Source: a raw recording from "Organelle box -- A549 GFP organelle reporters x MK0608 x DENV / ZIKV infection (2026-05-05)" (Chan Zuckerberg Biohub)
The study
Live human lung adenocarcinoma A549 cells carrying one GFP organelle marker and one mCherry virus reporter are imaged with or without dengue (DENV) or Zika (ZIKV) infection, and with MK-0608, an inhibitor of viral genome replication, or its solvent DMSO.

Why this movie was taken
It is one of 16 fields from well D2, uninfected with DMSO, a vehicle control for the infected and drug-treated wells; fields may overlap. Top left: GFP-G3BP1, a stress granule marker (maximum projection, perhaps not the whole cell depth). Top right: label-free phase, one plane. Bottom left: mCherry pAL40, a DENV infection sensor; from general knowledge, such sensors are anchored in the endoplasmic reticulum and move into the nucleus when cut by the viral protease. Bottom right: merge, GFP green, mCherry magenta. Spinning-disk confocal, 0.353 µm per pixel. Only 4 frames, at 0, 6, 12 and 18 h after the first, so cells can move, divide or detach unseen between frames. Fluorescence is reduced in size, gamma 0.7, fixed contrast; the brightest parts can saturate. Bleaching, drift and focus are uncorrected. The field was not chosen for its content and may be uneventful.

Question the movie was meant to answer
Without virus or antiviral, how do the distribution and brightness of G3BP1 and the sensor, and the number and shape of the cells, compare across 18 h?

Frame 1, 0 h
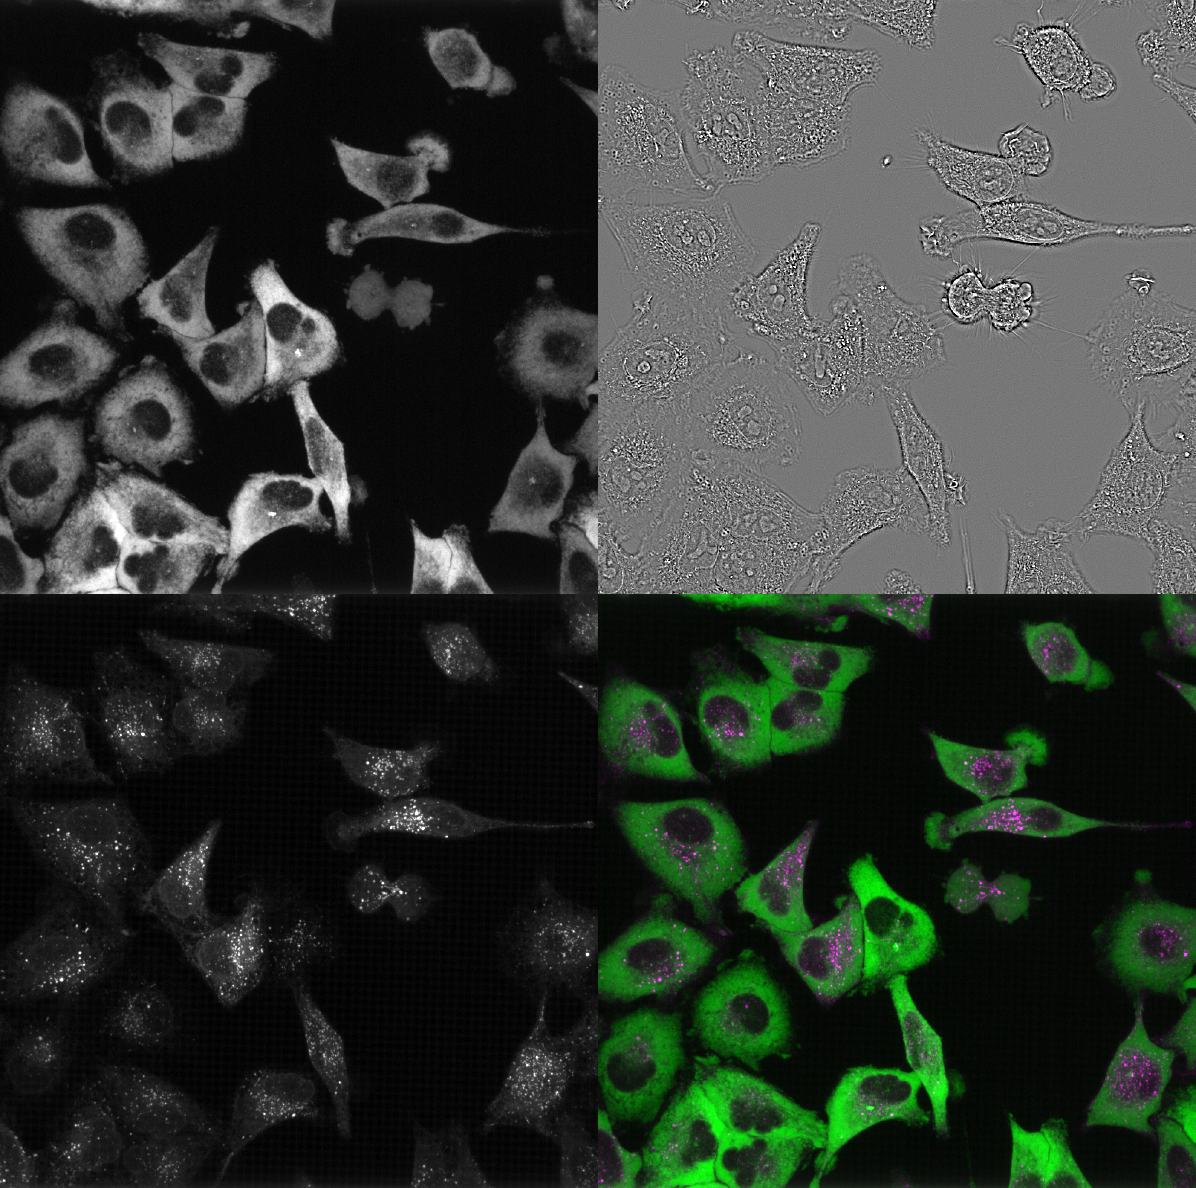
These A549 cells, an adherent epithelial lung cancer line, are growing uninfected in vehicle, which sets the baseline for G3BP1 and the sensor. G3BP1 is an RNA-binding protein that normally stays dispersed in the cytosol. In other work, when stress stalls translation and releases mRNA, it condenses with that RNA into stress granules. The sensor should stay on ER membranes unless viral protease cuts it and frees mCherry to enter the nucleus.

The population shows no general stress response and is proliferating. G3BP1 fills the cytoplasm and leaves nuclei dark, and its level varies between cells, probably through unequal reporter expression. A few cells hold one or two compact bright G3BP1 spots, up to about 2 µm across, beside the nucleus. They are too few to suggest general stress and may be small granules or aggregates of overexpressed protein.

The sensor is not concentrated in nuclei, consistent with an uncut reporter. Nuclei do carry a haze about as bright as the nearby cytoplasm, from ER above and below them or a little nuclear mCherry. The cytoplasmic haze fits ER, but the bright perinuclear puncta do not; they are probably mCherry persisting in lysosomes, or aggregates.

Spread cells form islands covering about half the field, with open space left to grow into. One rounded cell is in cytokinesis, pinched into two lobes and still tethered by retraction fibres. Its sensor puncta gather near the waist and are shared unequally between the lobes. Several neighbours have lobed or multiple nuclei, suggesting earlier faulty divisions.

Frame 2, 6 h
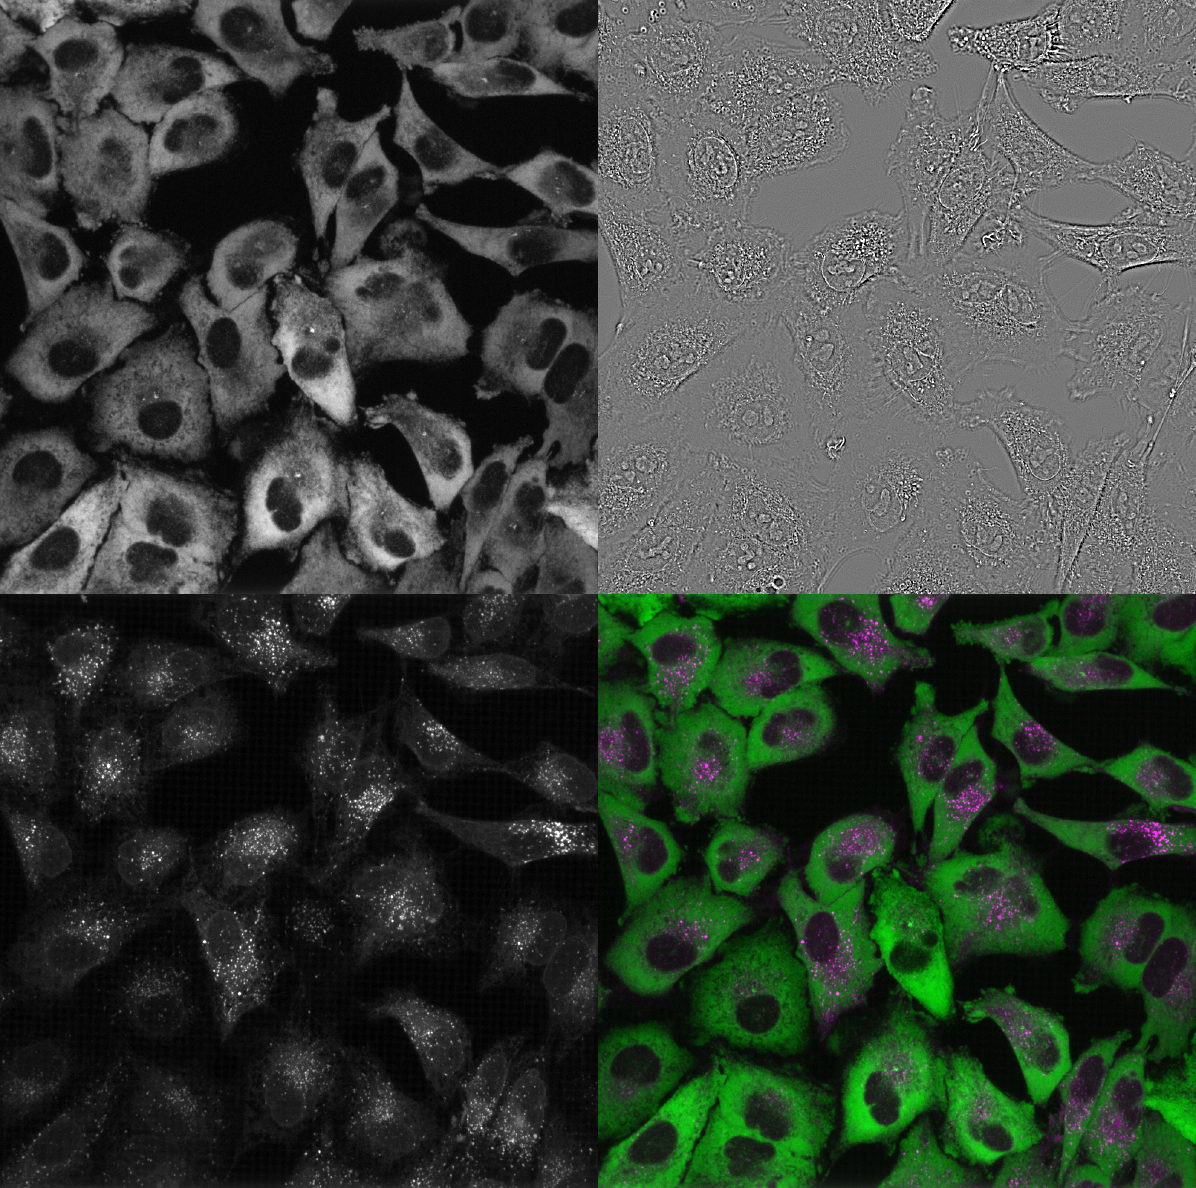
The cells are spreading, moving and closing the gaps between islands, and they now cover about three quarters of the field rather than half. Division and migration probably both contribute; many cells within the islands can be matched after six hours, but most of those in the open space cannot. The cell in cytokinesis has gone from its place, and its daughters cannot be identified with confidence. At 0 h several cells beside the open space carried rounded, ruffled lobes at one end; fewer do now, although many cells there are still elongated.

G3BP1 remains dispersed, so there is still no general stress response. Two cells recognisable by their nuclei, one with a small satellite nucleus and one lobed, each still hold a bright, smaller-looking G3BP1 spot. That favours persistent aggregates over stress granules, which usually dissolve once stress ends, although re-formation is possible. The brightest cells are dimmer as a group, while the typical level falls only about 10% and the lobed-nucleus cell is not dimmer around its nucleus. Uniform bleaching therefore cannot explain it all; spreading and thinning probably contribute.

The sensor is still no brighter in most nuclei than in nearby cytoplasm, and faint rims around some of them fit ER-continuous nuclear envelope, supporting an uncut reporter. Its puncta remain clustered beside nuclei, as lysosomes would.

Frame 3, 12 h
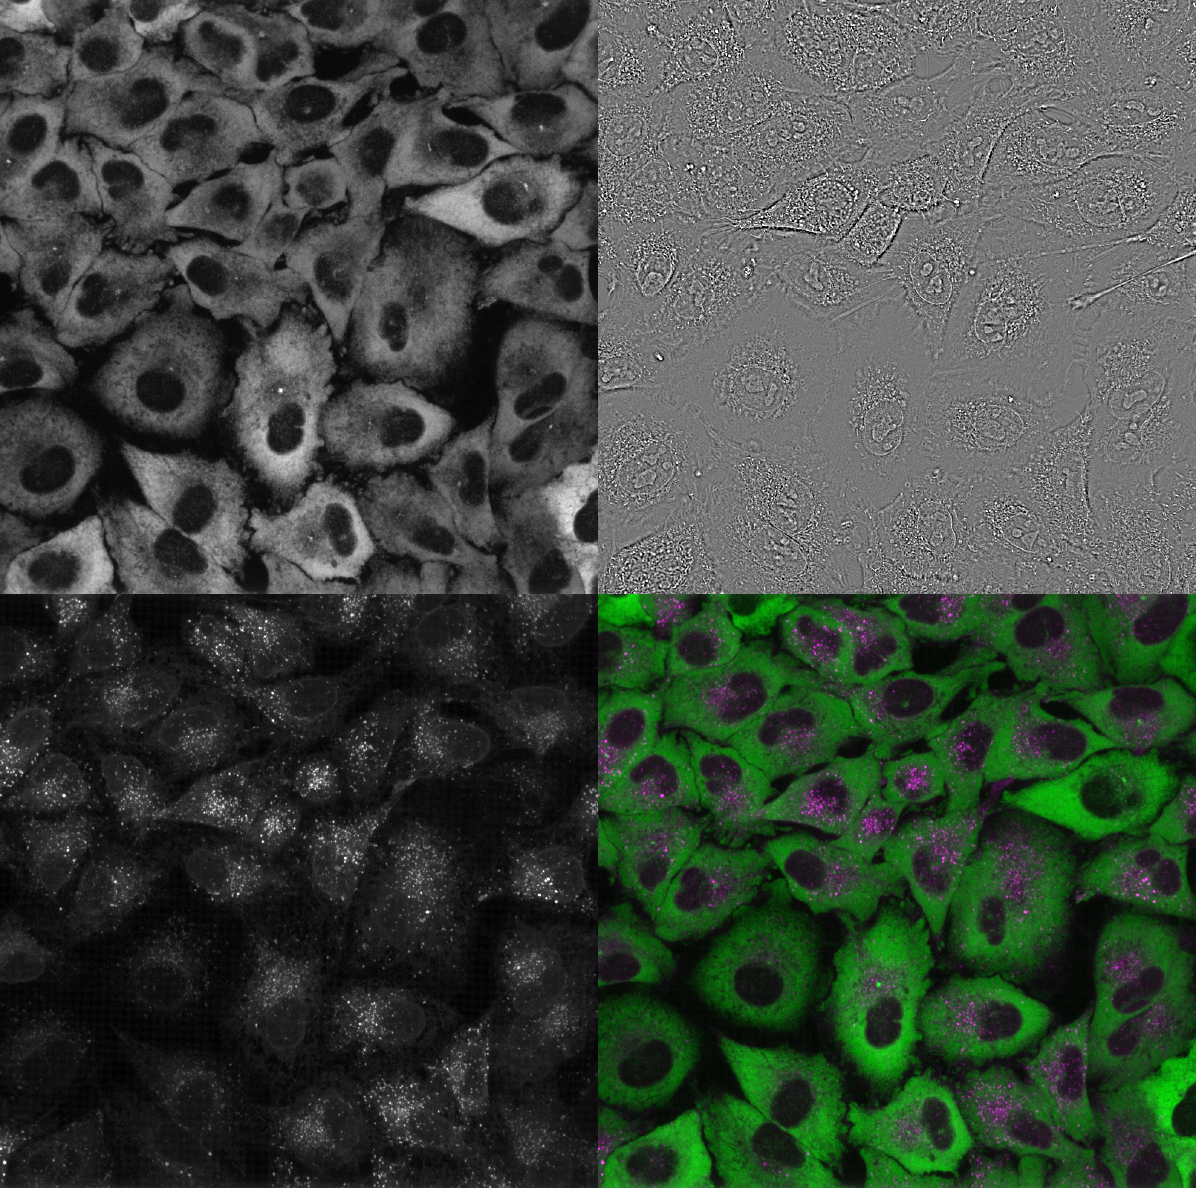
The cells have closed most of the open space, covering about 90% of the field, and are settling into a nearly continuous sheet. Many of the elongated cells are gone, and broader polygonal cells now meet along narrow seams, some with ruffled, spiky margins that suggest their edges remain active. More cells lie in the field, so proliferation probably continues alongside migration into it. Two small, adjacent cells with compact nuclei and dense sensor puncta may be recent daughters, although no division was captured.

G3BP1 stays dispersed despite the crowding, so neither vehicle nor rising density has triggered a general stress response. A cell with a notched nucleus, probably the lobed one seen earlier, still has a single bright spot nearby, further favouring a stable aggregate. A second bright cell, with a large round nucleus, a small satellite nucleus, a bright spot and few sensor puncta, may be the satellite-nucleus cell. It would have migrated about 90 µm in six hours, so the match is only probable.

The sensor is still not concentrated in nuclei and leaves faint rims around them, as expected without viral protease. Its perinuclear puncta persist but vary widely between cells, probably reflecting unequal expression or lysosomal load. In a large cell with a round nucleus, followed since 0 h, they have thinned out.

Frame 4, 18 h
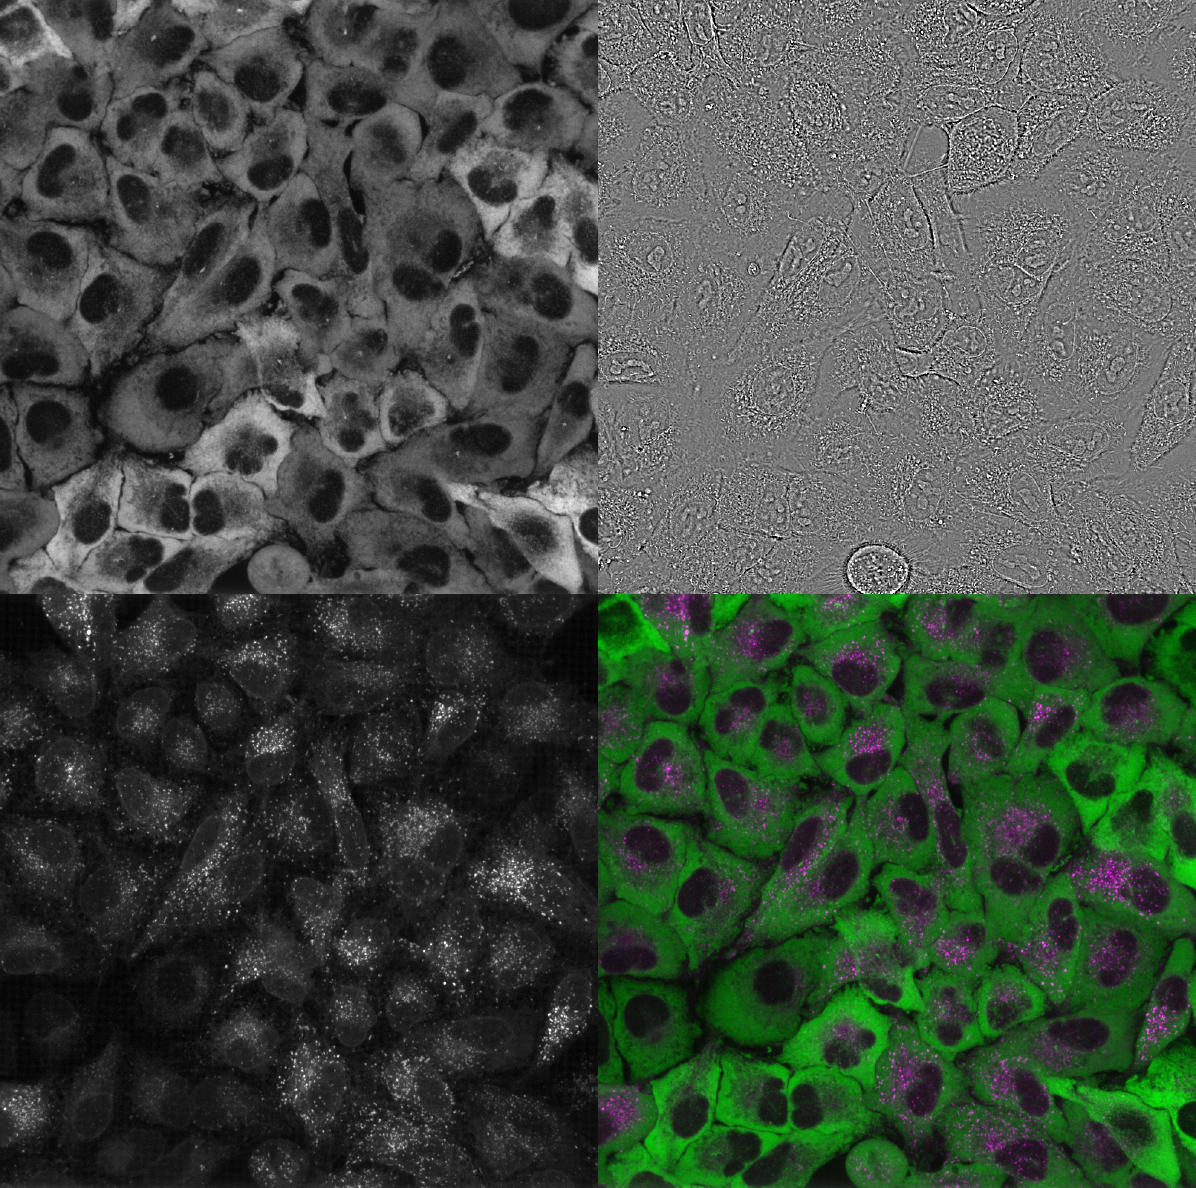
The cells have packed into a nearly confluent sheet and are still dividing. More nuclei lie in the field, the gaps around the large spread cells have filled, and many cells are smaller. One cell has rounded up for mitosis and is probably in metaphase. G3BP1 fills it without a dark round nucleus, as expected once the nuclear envelope breaks down, but is partly excluded from a narrow bar about 8 µm long across the middle. Sensor puncta lie on either side of that bar, as expected if chromosomes aligned on a plate, seen edge-on, exclude cytosol and organelles. Retraction fibres and a smooth, unblebbed outline also argue against death. Two adjacent cells with matching G3BP1 levels and facing notched nuclei may be sisters.

G3BP1 remains dispersed with only scattered specks, so 18 h of filming in vehicle has shown no general stress response. The notched-nucleus cell and its bright spot can no longer be identified, so the spot's persistence beyond 12 h is untested.

The sensor is still not concentrated in nuclei, consistent with no cleavage. The large round-nucleus cell, which had a clear cluster of puncta at 0 h, now has almost none, yet its fainter haze around the nucleus remains. Puncta load therefore changes within a cell over hours, perhaps through clearance, dilution as the cell spreads, bleaching or focus, and is not a fixed trait.

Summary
These uninfected A549 cells behaved as a growing epithelial population without a general stress response. G3BP1 stayed dispersed in the cytosol, as expected while translation continues without widespread mRNA release. The sensor was never concentrated in nuclei, as expected without viral protease.

At 0 h, islands of cells covered about half the field, and one cell was in cytokinesis. By 6 h, cells had spread and moved into the gaps, covering about three quarters. By 12 h, broader polygonal cells formed a nearly continuous sheet. By 18 h, cells were packed close to confluence (about 97% covered), many were smaller, and one had rounded up with a bar excluding G3BP1, probably a metaphase plate. Cell number in the field roughly doubled, from about 30 to just over 60. The 23.6 h doubling time reported for untreated A549 cells [PMC7781920] would give about 1.7-fold, so migration into the field probably contributed.

A few cells held lone bright G3BP1 spots. One was seen beside a lobed nucleus at 0 and 6 h, and probably again at 12 h; a second, in a cell with a satellite nucleus, was seen at 0 and 6 h and possibly at 12 h. This favours stable aggregates over transient stress granules.

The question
The movie answers partly. Distribution is clear in all four frames: G3BP1 stays diffuse with rare spots, and the sensor stays as faint haze, nuclear rims and perinuclear puncta. Nuclei are not empty of sensor: they carry haze about as bright as nearby cytoplasm, a baseline that nuclear gain in infected wells must exceed. The growth in cell number and the change from separate, partly elongated cells to a packed sheet are also clear (0 against 18 h), although division and migration cannot be separated.

Brightness changed little. Mean G3BP1 per cell area fell about 15% by 6 h, mainly in the brightest cells, and ended about 15% lower. Mean sensor was flat to 12 h and ended about 15% higher. In three other fields of this well, which may overlap, G3BP1 ended 3 to 23% lower and the sensor between 4% lower and 20% higher, so small changes here should not be read as biology. Bleaching, cell thickness, changing cell membership and saturation all interfere. One vehicle field cannot show the effect of virus, drug or DMSO itself.

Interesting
Some of the brightest G3BP1 cells have very few sensor puncta, above all one cell at 12 h and two bright clusters at 18 h. Their grouping could reflect clones with unequal reporter integration or silencing. Confidence is low: across cells the inverse relation is weak, other bright cells have ordinary puncta, and a cell followed from 0 to 18 h lost nearly all of its own. Per-cell intensities across all wells would test it, and matter because weak sensor cells could be scored falsely as uninfected.

The brightest sensor signal is punctate rather than ER-like. Puncta gathered near the waist of the dividing cell at 0 h, more in one lobe than the other; in HeLa cells, particle-laden endolysosomes cluster along the central spindle in anaphase [PMC8781846]. mCherry keeps its fluorescence in lysosomes and can be cut from its fusion partner there [PMC3931630], so lysosomal mCherry, perhaps delivered by ER-phagy, is plausible. Confidence is moderate. LysoTracker or LAMP1 co-imaging and autophagy inhibition would test it.

Lobed or multiple nuclei recur in every frame. They could reflect chromosomal instability, failed cytokinesis or phototoxicity, though they were already present at 0 h. Confidence is high for the shapes, low for the cause. DNA labelling with imaging every few minutes, against unlabelled parental cells, would help.

